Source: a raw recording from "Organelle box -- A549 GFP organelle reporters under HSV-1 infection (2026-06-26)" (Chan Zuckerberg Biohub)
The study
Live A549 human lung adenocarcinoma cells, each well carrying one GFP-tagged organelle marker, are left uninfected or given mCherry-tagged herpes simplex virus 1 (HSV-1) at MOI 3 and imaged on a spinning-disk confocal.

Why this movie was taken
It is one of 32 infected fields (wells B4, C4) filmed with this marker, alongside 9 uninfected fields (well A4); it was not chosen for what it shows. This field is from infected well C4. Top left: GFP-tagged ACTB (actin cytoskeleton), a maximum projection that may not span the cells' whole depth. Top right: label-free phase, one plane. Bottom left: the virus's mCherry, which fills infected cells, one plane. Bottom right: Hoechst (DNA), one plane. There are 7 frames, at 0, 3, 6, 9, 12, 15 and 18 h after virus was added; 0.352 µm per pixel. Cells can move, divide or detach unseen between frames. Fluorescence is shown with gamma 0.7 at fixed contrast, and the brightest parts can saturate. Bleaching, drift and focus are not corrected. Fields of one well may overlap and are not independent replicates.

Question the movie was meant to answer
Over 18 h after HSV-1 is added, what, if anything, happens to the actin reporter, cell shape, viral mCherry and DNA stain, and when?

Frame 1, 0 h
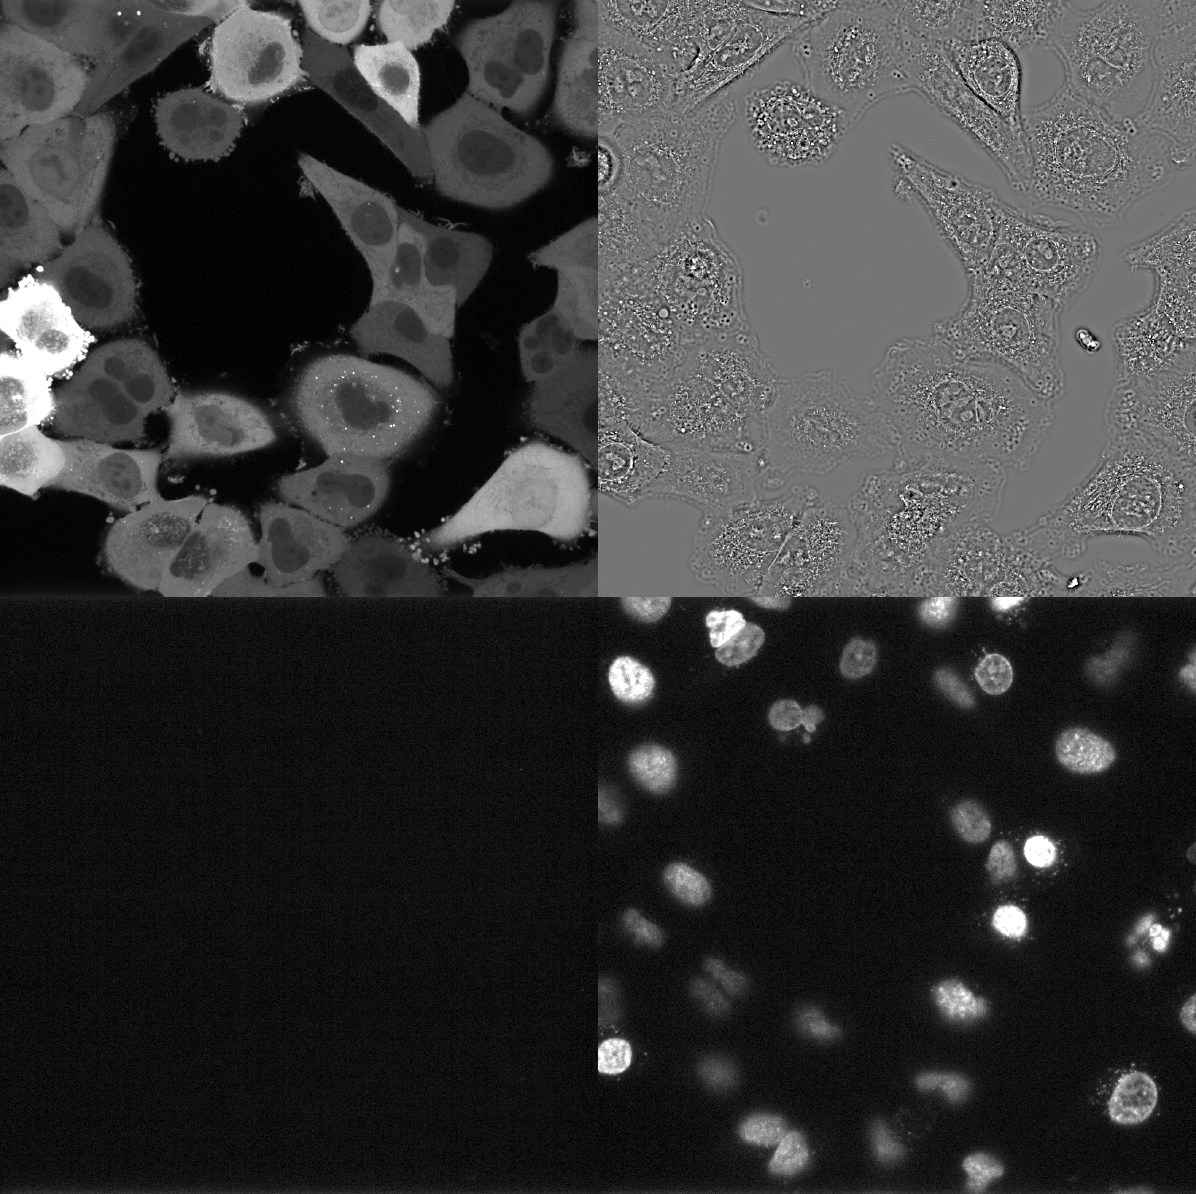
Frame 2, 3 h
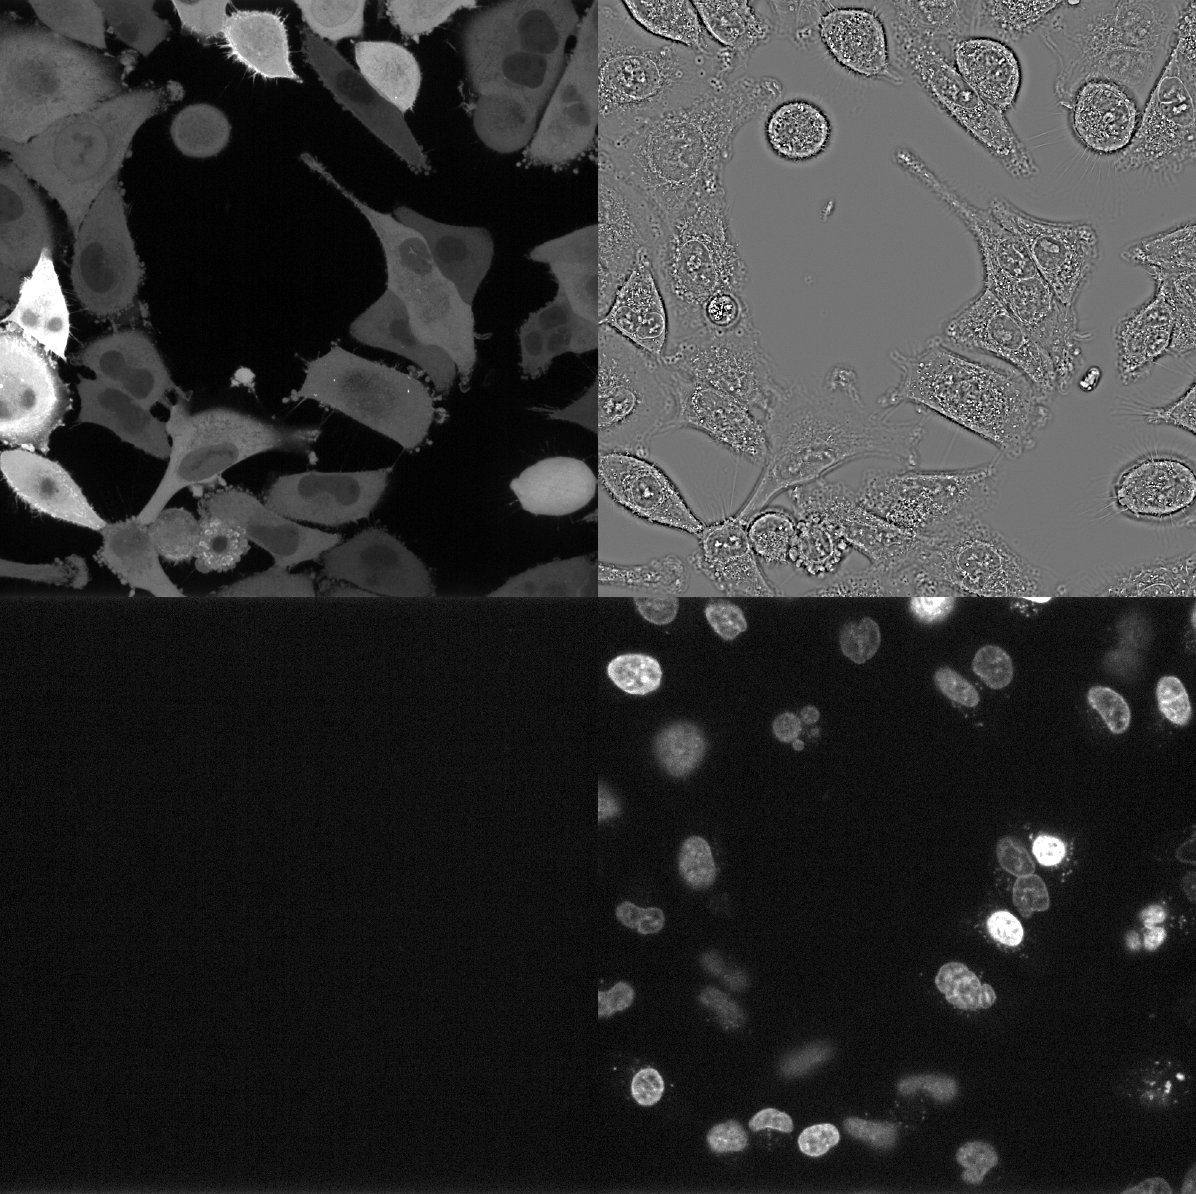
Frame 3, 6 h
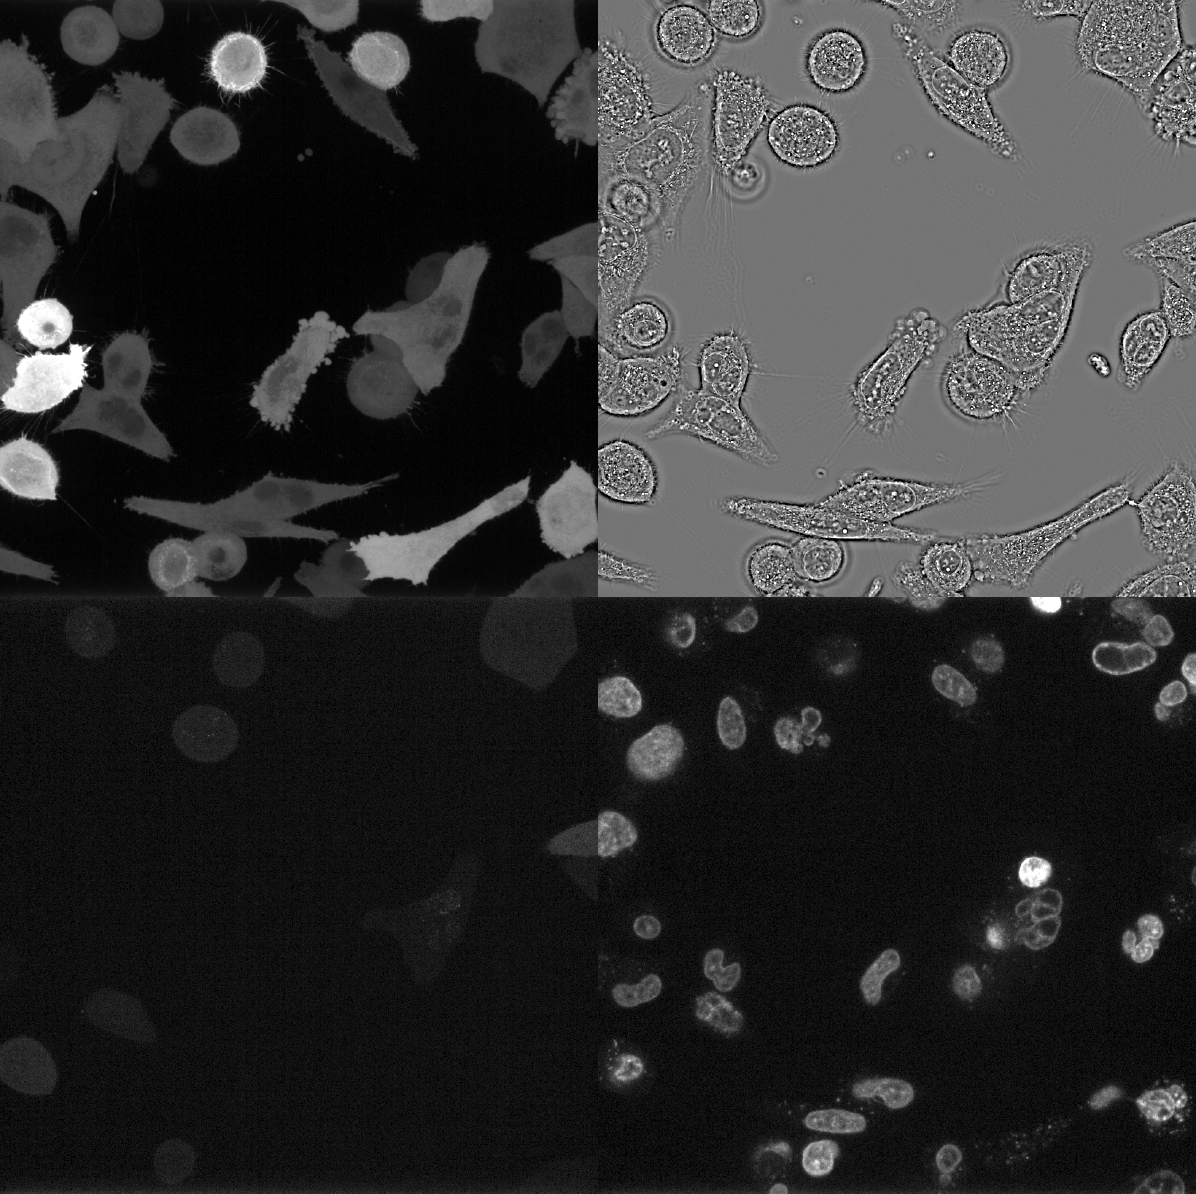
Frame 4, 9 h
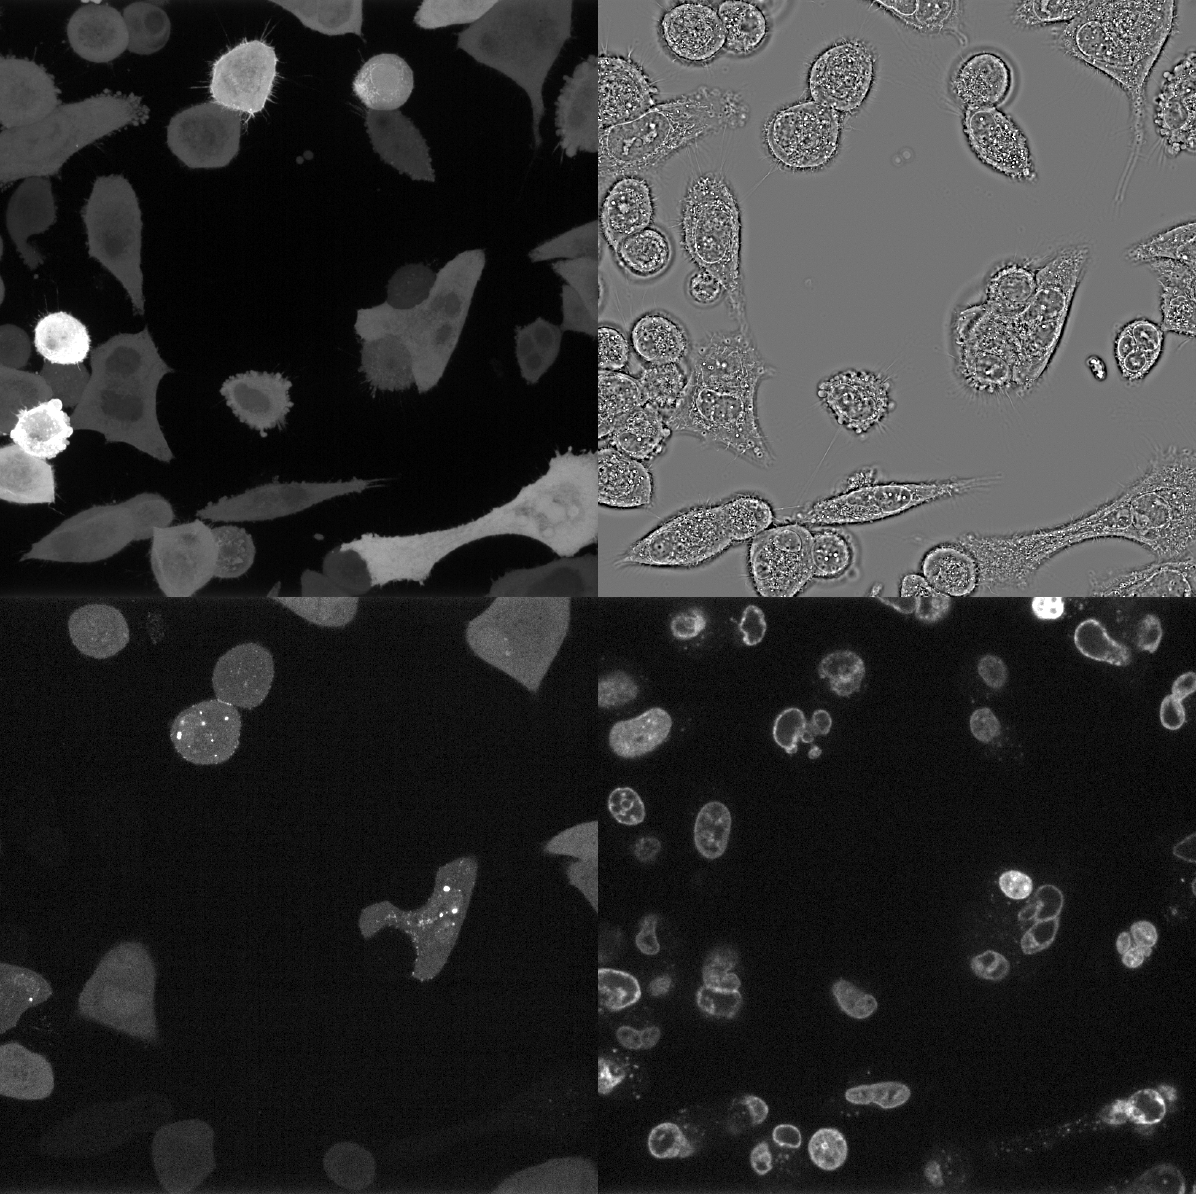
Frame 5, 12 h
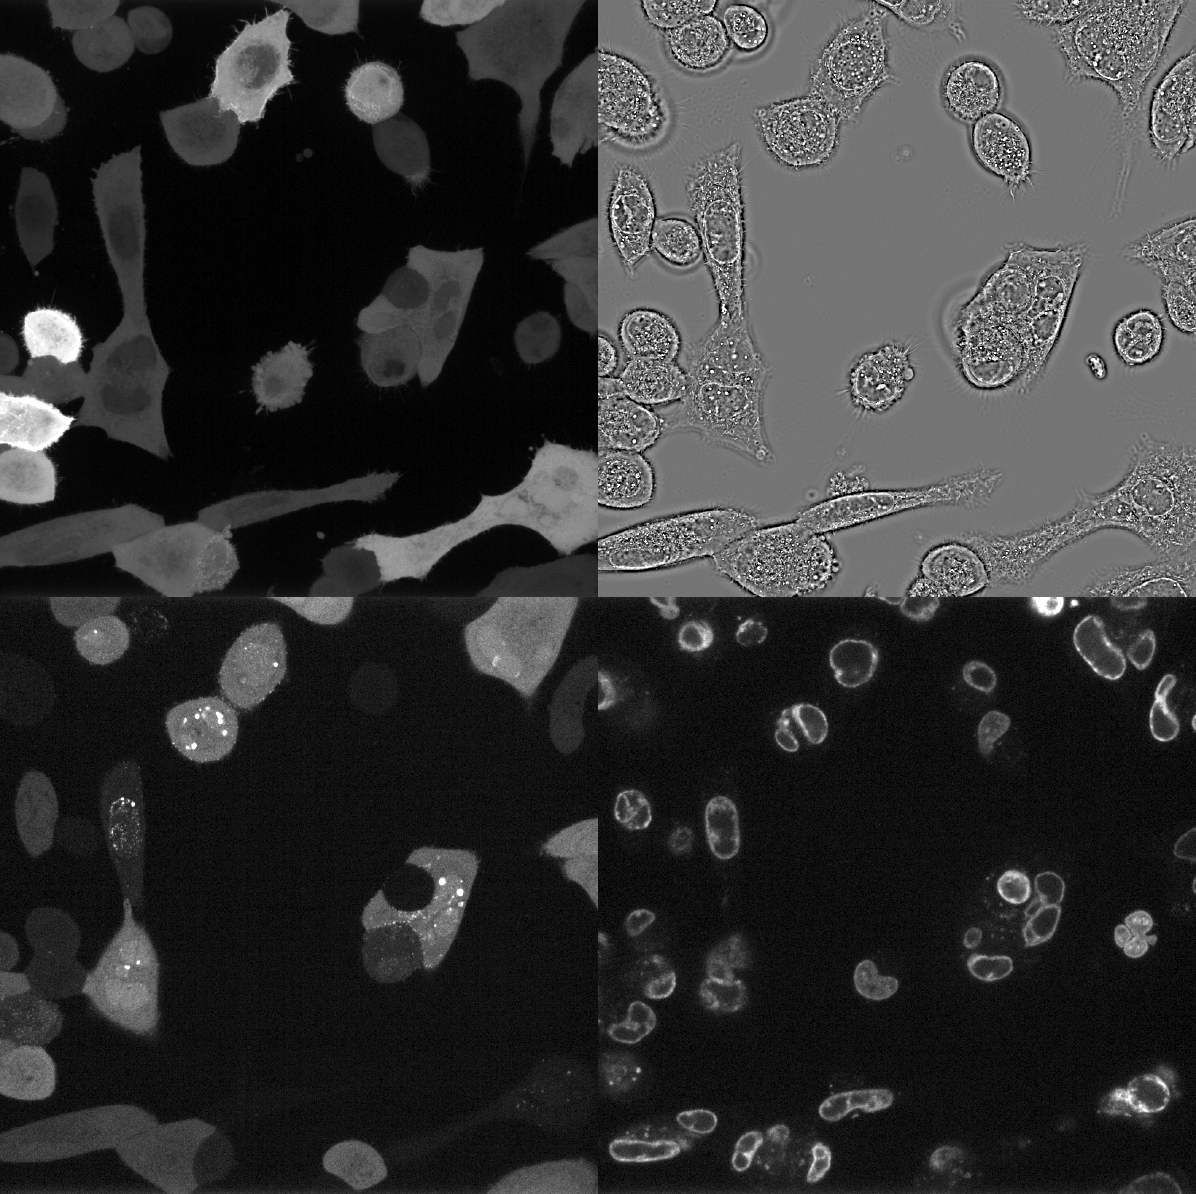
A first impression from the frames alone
Population-wide contraction is finished before most cells show viral expression. Seen: cell cover falls from about 68% to 57% at 3 h with no mCherry, and to about 40% at 6 h, when only about a dozen cells are faintly positive. It then stays level while mCherry spreads to most of the cell area. The uninfected fields spread instead. Cells that turn positive only at 15-18 h had already rounded or blebbed by 6 h. Inference: the trigger acts on nearly all cells at once and does not scale with reporter output. It could be virion binding or entry signalling, tegument or immediate-early proteins, a factor from neighbours, or something in the inoculum itself. Later viral output neither deepens nor reverses the loss of area.

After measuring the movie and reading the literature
HSV-infected cells pull in before mCherry is visible
In four of four herpes-infected fields, but neither of two uninfected ones, lung-cancer cells pulled in to a clearly smaller footprint over about 6 to 12 hours, starting before the virus's red reporter could be seen in most of them; what triggers this was not tested.

What caused the contraction was not tested: there is no mock inoculum, inactivated virus or expression block, and mCherry is a single plane cut at a display threshold.

What is seen is clear. In the main field actin-GFP cover falls from 0.675 at 0 h to 0.563 at 3 h and 0.398 at 6 h, then stays at 0.39-0.41. Single-plane phase shows the same fall, so the GFP projection or dimming did not make it, and nuclear objects do not drop through 12 h. This is footprint, not volume. At 3 h mCherry in this field is at background; at 6 h 14 of 39 nuclear objects score positive, one to three of them probably false.

Contraction occurs in 4 of 4 infected fields (two wells) and in 0 of 2 uninfected fields (one well), which spread to at least 0.90. It is essentially finished by 6 h in 3 of 4; B4_8 begins after 3 h and falls until 12 h. Two fields later regain a little cover. Cells do not contract together: 15%, 29% and 72% are under 500 µm2 at 0, 3 and 6 h in the main field.

Whether contraction is independent of viral expression is unresolved. At 6 h, area does not predict mCherry onset (n=78, rho 0.05), but area is by then near its floor. At 3 h, smaller cells turn positive sooner (n=44, rho 0.40, p 0.01) and stronger phase texture goes with brighter mCherry at 9 h (n=41, rho 0.54). Against that link, only one of four fields reaches p below 0.05 for area; adding border cells reduces the texture link to 0.30 (n=86), it is absent in the main field, and it vanishes in the 64 cells not positive by 6 h. Circularity at 0 h also goes with earlier onset, and the area relation reverses at 9 h. Rounded cells may also be easier to detect in the mCherry plane. A chromatin test for hidden infection in dark cells was confounded by focus, and texture variation in those nuclei stayed near control level.

I favour ordinary early HSV rounding tied to early viral expression (55%), over a virion-delivered trigger (25%) or an inoculum or well effect (15%). The record reports none of this. The nearest opened paper followed HSV-1-GFP shape change live but skipped 0-8 h; reporter onset is already known to differ by over 3 h between cells. What remains new is a 3 h and 6 h footprint curve beside reporter onset in A549, a refinement of a known effect.

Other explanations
1. Virion-delivered or entry trigger (binding signal, tegument), independent of new viral expression: about 25%. For: 11 dark and 7 positive cells in the main field are equally small at 6 h; no 6 h link between area and onset (n=78); no texture link among 64 cells not positive by 6 h. Against: contraction is staggered over hours, B4_8 shows none by 3 h, and the pooled 3 h association points towards expression. The 6 h test is weak because area is near its floor; the 64-cell test is weak because mCherry at 9 h has little range there.
2. Inoculum component or well difference: about 15%. For: the only control is one well with lower starting cover, and no mock inoculum is described. Against: gradual onset, no full recovery, and two infected wells agree.
3. Factor from early-infected neighbours: about 4%, not tested.
4. Imaging artefact: about 1% for the contraction itself. GFP is a maximum projection that may miss depth, so this is footprint and not volume, but single-plane phase gives the same fall and controls handled the same way spread. The single mCherry plane is a real concern for the timing: flat cells may be under-detected, so 'before expression' cannot be claimed, and rounding could inflate the 3 h link. A focus proxy, nuclear sharpness, correlated 0.16 with mCherry at 9 h (p 0.15), which does not exclude it. Registration gave a 109 px jump in C4_9 at 6 h, not resolved; tracked cells look aligned by eye in a check.

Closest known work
Nearest opened: PMC6249643 (passages). Live holo-tomography of HSV-1-GFP in HeLa at MOI 10, sampled at 0 then 8-16 h, CPE seen from 8-10 h. Same: live HSV-1 shape change with a reporter. Differs: nothing sampled between 0 and 8 h; HeLa. What is left as new is only the footprint curve at 3 and 6 h beside reporter onset in A549.
PMC5671993 (passages): HSV-1 with mCherry-NLS under the CMV promoter in Vero cells, MOI 5; onsets differ by more than 3 h, most between 100 and 300 min. Same: staggered mCherry. Differs: no contraction measured in the passages read.
PMC5215335 (passages): HSV-1 pUL7-pUL51 stabilises focal adhesions; mutants round up faster. Same: rounding in HSV-1 infection. Differs: no timing against reporter onset in the passages read.
PMC10374626 (passages): HSV-1 single-cell imaging, mainly HeLa; one subpopulation with higher viral expression is smaller and rounder, yet cell size overall does not correlate with viral expression. The second point does not favour a simple size-expression link. Differs: not the same live cell over time in the passages read.
PMC5425256 (passages): vaccinia early protein F11 is needed for ROCK-driven contraction from 2 h. Same kind of effect, different virus.
PMC6570482 (passages): most HSV-1-exposed fibroblasts had some viral transcripts, so reporter-dark need not mean expression-free.
PMC13431605 (abstract only): HSV-1 US3 drives F-actin remodelling.

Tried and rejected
Chromatin rim versus centre as an infection marker in mCherry-dark cells: dark nuclei in infected fields had lower centre/rim ratios than the two controls (1.27-1.43 vs 2.0-2.2 at 3 h; 1.02-1.13 vs 1.85-1.97 at 6 h), but nuclear sharpness rose in parallel (about 0.085 to 0.14-0.20), so rounding moves nuclei into the Hoechst plane and the ratio is confounded. Texture variation was 0.46-0.55 in positive nuclei at 6 h but 0.29-0.36 in dark ones, against 0.28 in controls: no replication marker was shown in dark cells, which goes against hidden infection being advanced there.
Area versus onset at 6 h: null, but near the floor. At 9 h the sign reverses (rho -0.35), unexplained.
Dark versus positive area at 6 h disagrees between fields: C4_9 532 vs 353 µm2 (23 and 9 cells), B4_8 519 vs 1246 (19 and 3), B4_3 400 vs 368 (23 and 2), main 404 vs 448 (11 and 7).
Tracking from 3 h kept 8, 11, 14 and 11 non-border cells per field, of 34-41 objects. Several measures, time references and thresholds were tried, so p-values are uncorrected.

